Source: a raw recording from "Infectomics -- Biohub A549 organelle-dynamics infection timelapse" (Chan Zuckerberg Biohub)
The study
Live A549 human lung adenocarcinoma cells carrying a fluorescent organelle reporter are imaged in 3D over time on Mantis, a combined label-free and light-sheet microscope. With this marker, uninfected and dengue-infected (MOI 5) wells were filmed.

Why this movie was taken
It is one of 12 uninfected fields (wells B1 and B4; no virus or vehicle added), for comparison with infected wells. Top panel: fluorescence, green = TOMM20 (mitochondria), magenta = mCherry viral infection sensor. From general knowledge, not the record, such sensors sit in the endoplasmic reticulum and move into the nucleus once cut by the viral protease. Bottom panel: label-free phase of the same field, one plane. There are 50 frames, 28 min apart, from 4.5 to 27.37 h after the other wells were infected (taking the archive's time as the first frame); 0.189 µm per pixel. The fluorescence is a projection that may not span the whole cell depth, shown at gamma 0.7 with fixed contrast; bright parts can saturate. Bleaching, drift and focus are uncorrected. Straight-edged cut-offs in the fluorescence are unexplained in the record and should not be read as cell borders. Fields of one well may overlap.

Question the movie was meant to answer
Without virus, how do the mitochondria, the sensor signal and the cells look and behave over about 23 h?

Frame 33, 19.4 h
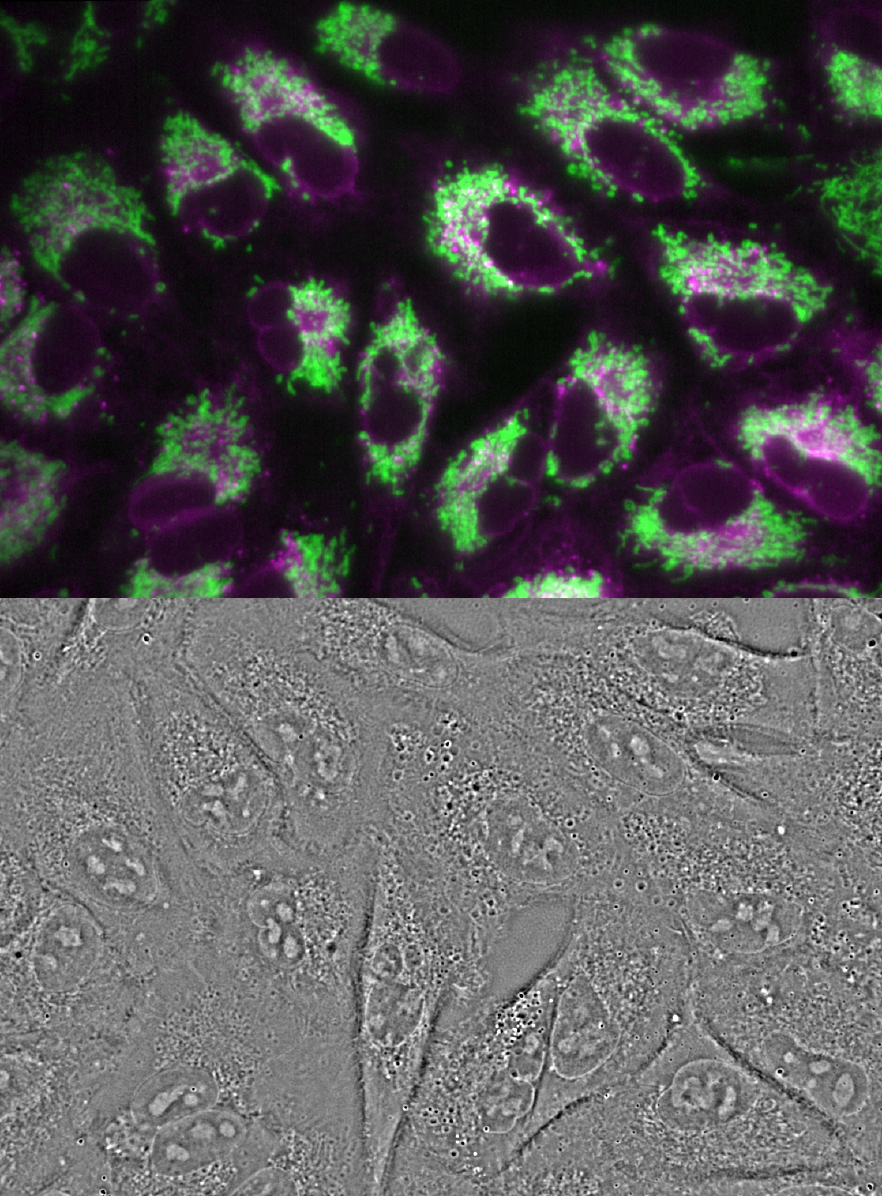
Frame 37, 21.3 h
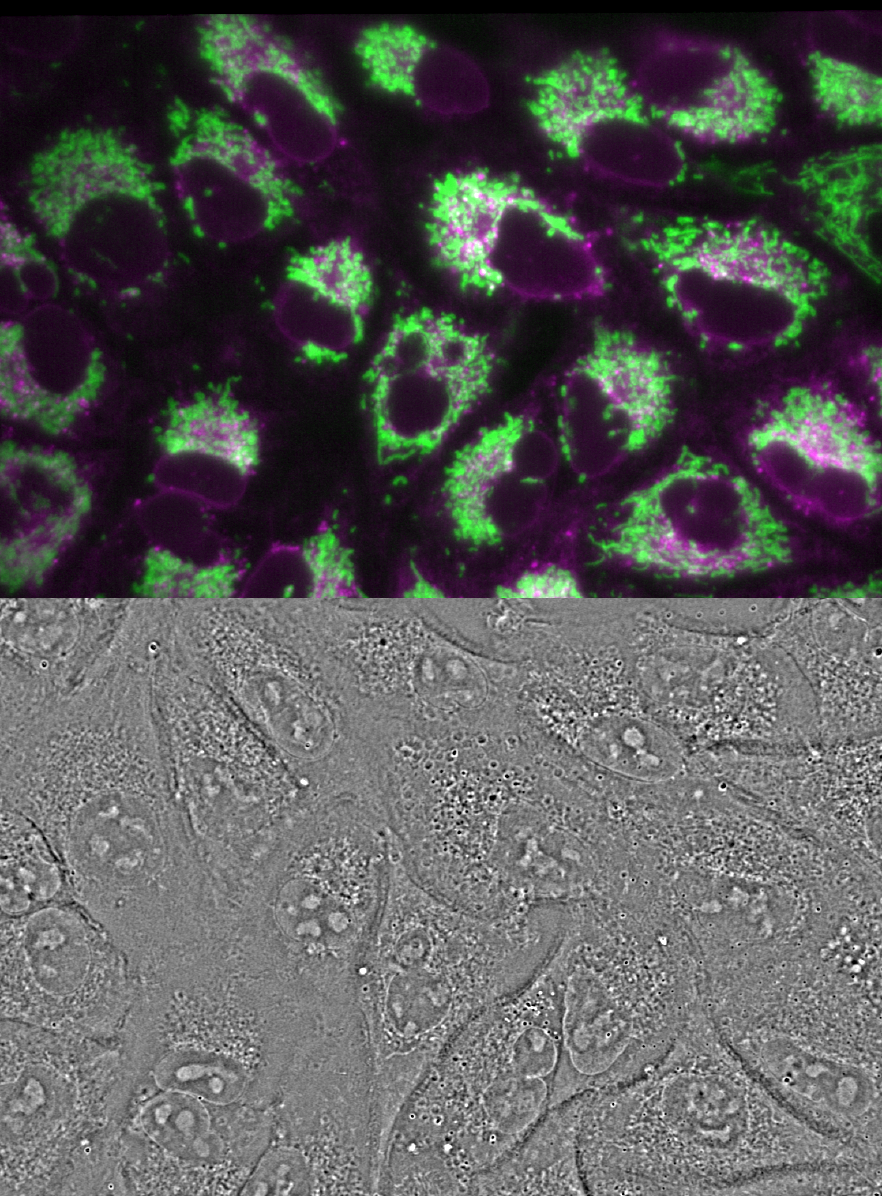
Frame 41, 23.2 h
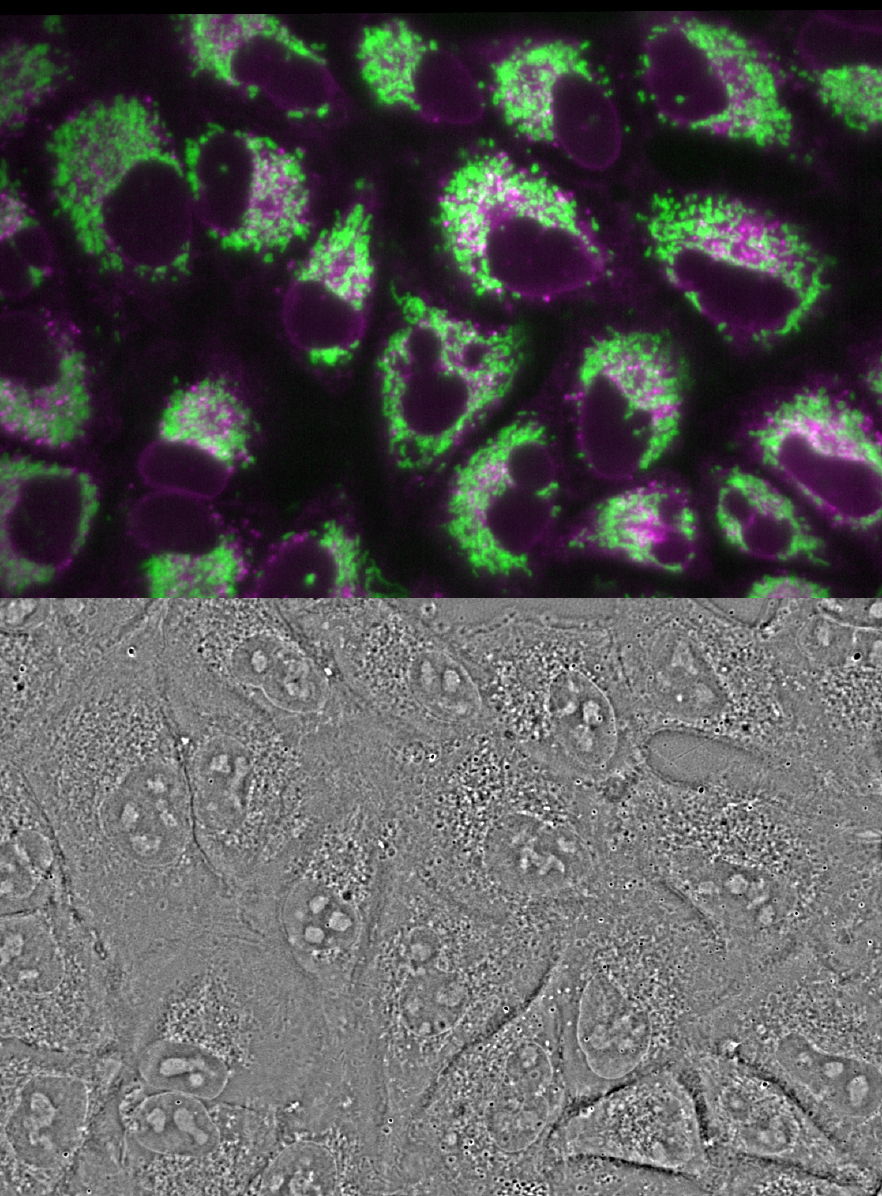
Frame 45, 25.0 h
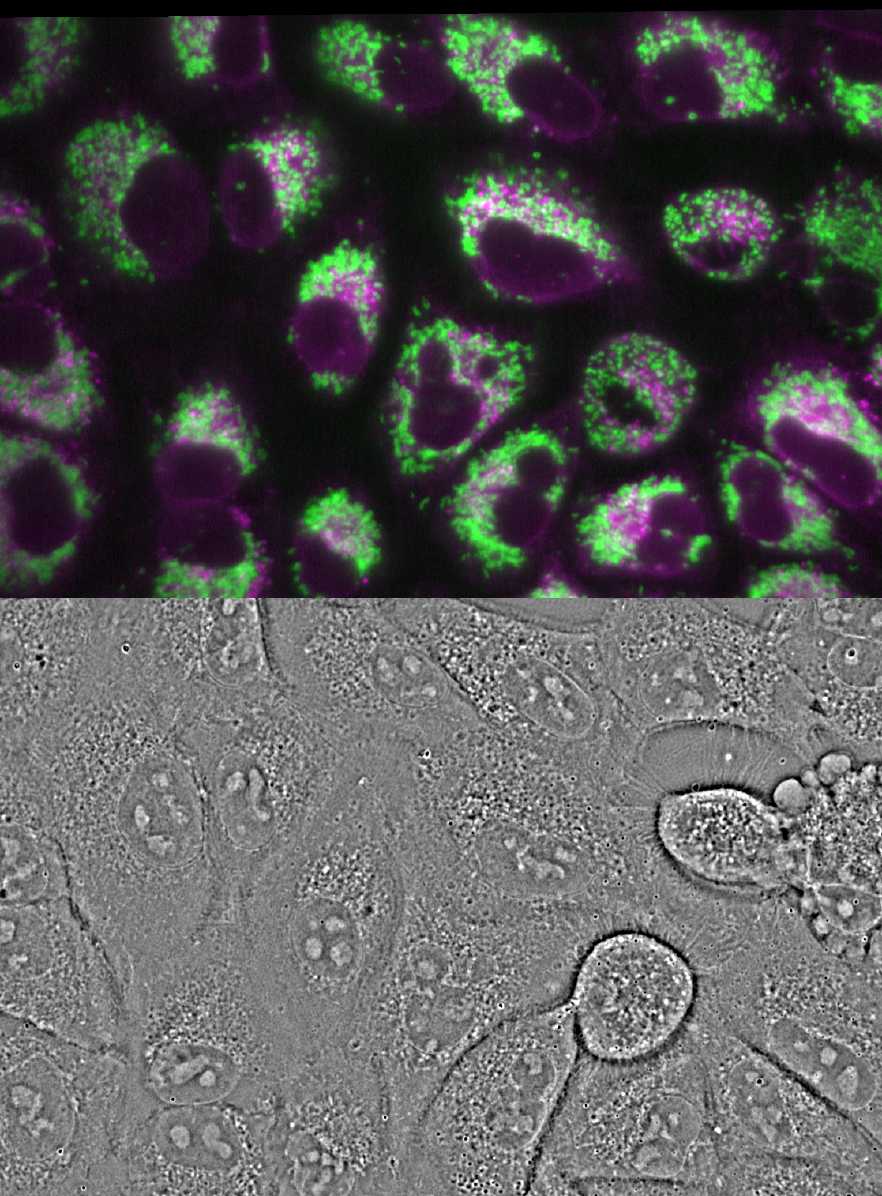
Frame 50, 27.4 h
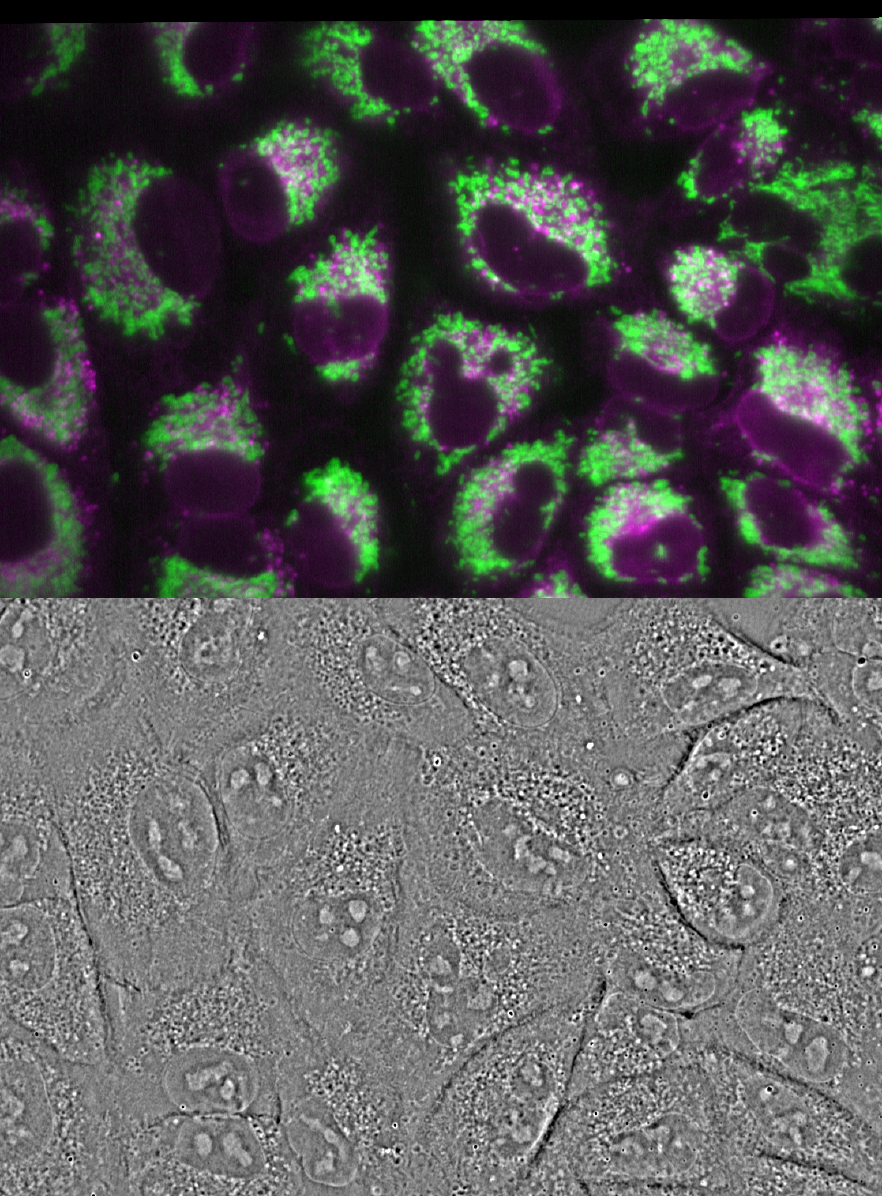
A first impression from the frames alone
A TOMM20-positive body stays isolated inside the nuclear silhouette as the post-mitotic nucleus becomes continuous. Seen: after division this daughter has a compartmented nucleus with mitochondria in the clefts. From about 25.0 h the nucleus looks broader and more continuous. A small spot, short bar-shaped by 27.4 h, remains near its middle and apart from the mitochondrial cluster in the sampled frames. A faint speck also lay over the mother's nuclear area at 21.3 h. Established: nuclear envelopes can form deep cytoplasmic tunnels, and nuclei can re-form as lobed or ring shapes around the spindle-pole region. Inference: lobes closing after mitosis may trap a mitochondrion in a tunnel or ring hole, cut off from the network. A mitochondrion lying above or below the nucleus would look the same in projection. The notes do not explain this spot.

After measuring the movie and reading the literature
Mitochondrion left in a closing nuclear cleft
After one lung cancer cell divided, a cleft in one daughter's nucleus closed and a small piece of mitochondrion stayed near the middle of the nuclear outline for about three hours, perhaps held in a membrane pocket, although the flattened images cannot show whether it is truly enclosed.

What cannot be settled comes first. These are projections, and mitochondria lying over nuclei are common in them, so projection alone could make an overlying mitochondrion look intranuclear. The z-stack test of enclosure could not be run here, nor any test of separation from the network.

The observation itself is confirmed, in 1 of 2 daughters of one division. The left daughter rebuilds its nucleus as two lobes with cytoplasm between them. At frame 43 a mitochondrial thread winds from the main cluster into the cleft. At 44 the thread is gone and a compact TOMM20-positive body sits in the cleft, on a line of sensor signal between the lobes. By 46 that line is a short patch and the outline looks continuous. The body is isolated in 7 of 7 frames, about 2.8 h, measuring 1.4-2.1 µm² with robust z 4-18. The sister shows no comparable body.

Trapping is partly supported. The order of events favours a body left in the closing cleft over one drifting across the nucleus. The sensor excess at the body is clearly above the 95th percentile of other mitochondria in 5 of 7 frames, so bleed-through is a poor explanation, but it is only level with it at 46 and just below at 49. If the sensor marks ER and envelope, as general knowledge suggests, membrane accompanies the body; ER over the nucleus could do the same, and I did not measure that control. The phase evidence is weak: values at the exact peak disagree between frames, and only a bright point within 5 px is consistent.

One other cell, in another field of the same well, starts similarly: a seam with a green spot just after mitosis. That spot fades within about four frames and the sensor fleck is uneven, so it supports the start, not the persistence. Two spots in a dengue-infected field have untraced origins and are not counted. No divisions were counted, so no frequency is claimed. The mother had a seam too, with a speck at 37 but none at the same place at 36.

The nearest known work opened is PMC9243388, which reviews envelope channels with a cytoplasmic core and the proposal that they arise from incompletely resolved invaginations after mitosis. Ring nuclei enclosing cytosol (PMC10822581) and mitochondria in nuclei (PMC7140638) are also known. What may be new is only the live sequence in one cell. Nucleus on all sides in the z-stack would support a pocket; a body wholly above or below an unindented nucleus would refute it.

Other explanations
1. Mitochondrion in a shallow groove, or lying with some ER wholly above or below the nucleus: about 33%. For: mitochondria over nuclei are common in these projections; weak phase evidence; control-level red at 46 and 49. Against: starts on the seam between lobes and stays near-central for 7 of 7 frames.
2. Body free in the nucleoplasm: about 3%. For: described in rat heart cells (PMC7140638). Against: arises on a sensor seam.
3. Not a mitochondrion (aggregate, autofluorescent granule, bleed-through): about 4%. Against: a mitochondrial thread reaches the site one frame earlier; similar size and brightness to small peripheral mitochondria; red clearly above controls in 5 of 7 frames. An autofluorescent granule is not excluded.
4. Noise, drift or repeated frames: excluded in practice; seven consecutive, differing frames.
5. Inherited mother's seam and speck: unlikely, the cell rounds up in mitosis at frame 38; a lineage tendency to lobed nuclei remains possible.

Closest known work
Nearest: PMC9243388 (nucleoplasmic reticulum review; opened in passages). Same: envelope channels with a cytoplasmic core, stable in interphase in live imaging, and the proposal (Fricker et al. 1997) that they come from incomplete resolution of invaginations after mitosis. Its reference list includes Lui et al. 2003 on HeLa nuclear tubules and mitochondria (not opened), which could reduce the novelty further. Left as possibly new: one live sequence of a mitochondrion staying behind as a cleft closes, if the z-stack confirms it.
PMC10822581 (opened): toroidal nuclei with a void holding cytosolic components, in 80% of screened lines; a counting tool, no followed mitochondrion in the passages read.
PMC7140638 (opened in passages): mitochondria in about 1% of rat cardiomyocyte nuclei; says improper mitosis is the usual explanation, disputed for these cells; fixed cells, direct contact with nucleoplasm.
PMC6929123 (opened in passages): hormone-driven cytoplasm-filled nuclear channels; no mitochondria in the passages read.
PMC4350100 (abstract only): nuclear lobulation after YB-1 knockdown.

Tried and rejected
Automated search for isolated green spots did not list the target; most tracks viewed were peripheral mitochondria or gaps between cells, so no counts or rates are used. First bleed-through control gave undefined values in most frames; repeated with edges excluded. First track of the B4_001000 spot was wrong from frame 31; redone in a check. Rim distances along fixed angles were too noisy. Phase at the exact green peak was inconsistent. The first version's claim that red exceeded the 95th percentile in all 7 frames was withdrawn: it is 5 of 7 clearly. The two dengue spots are no longer counted as repeats.

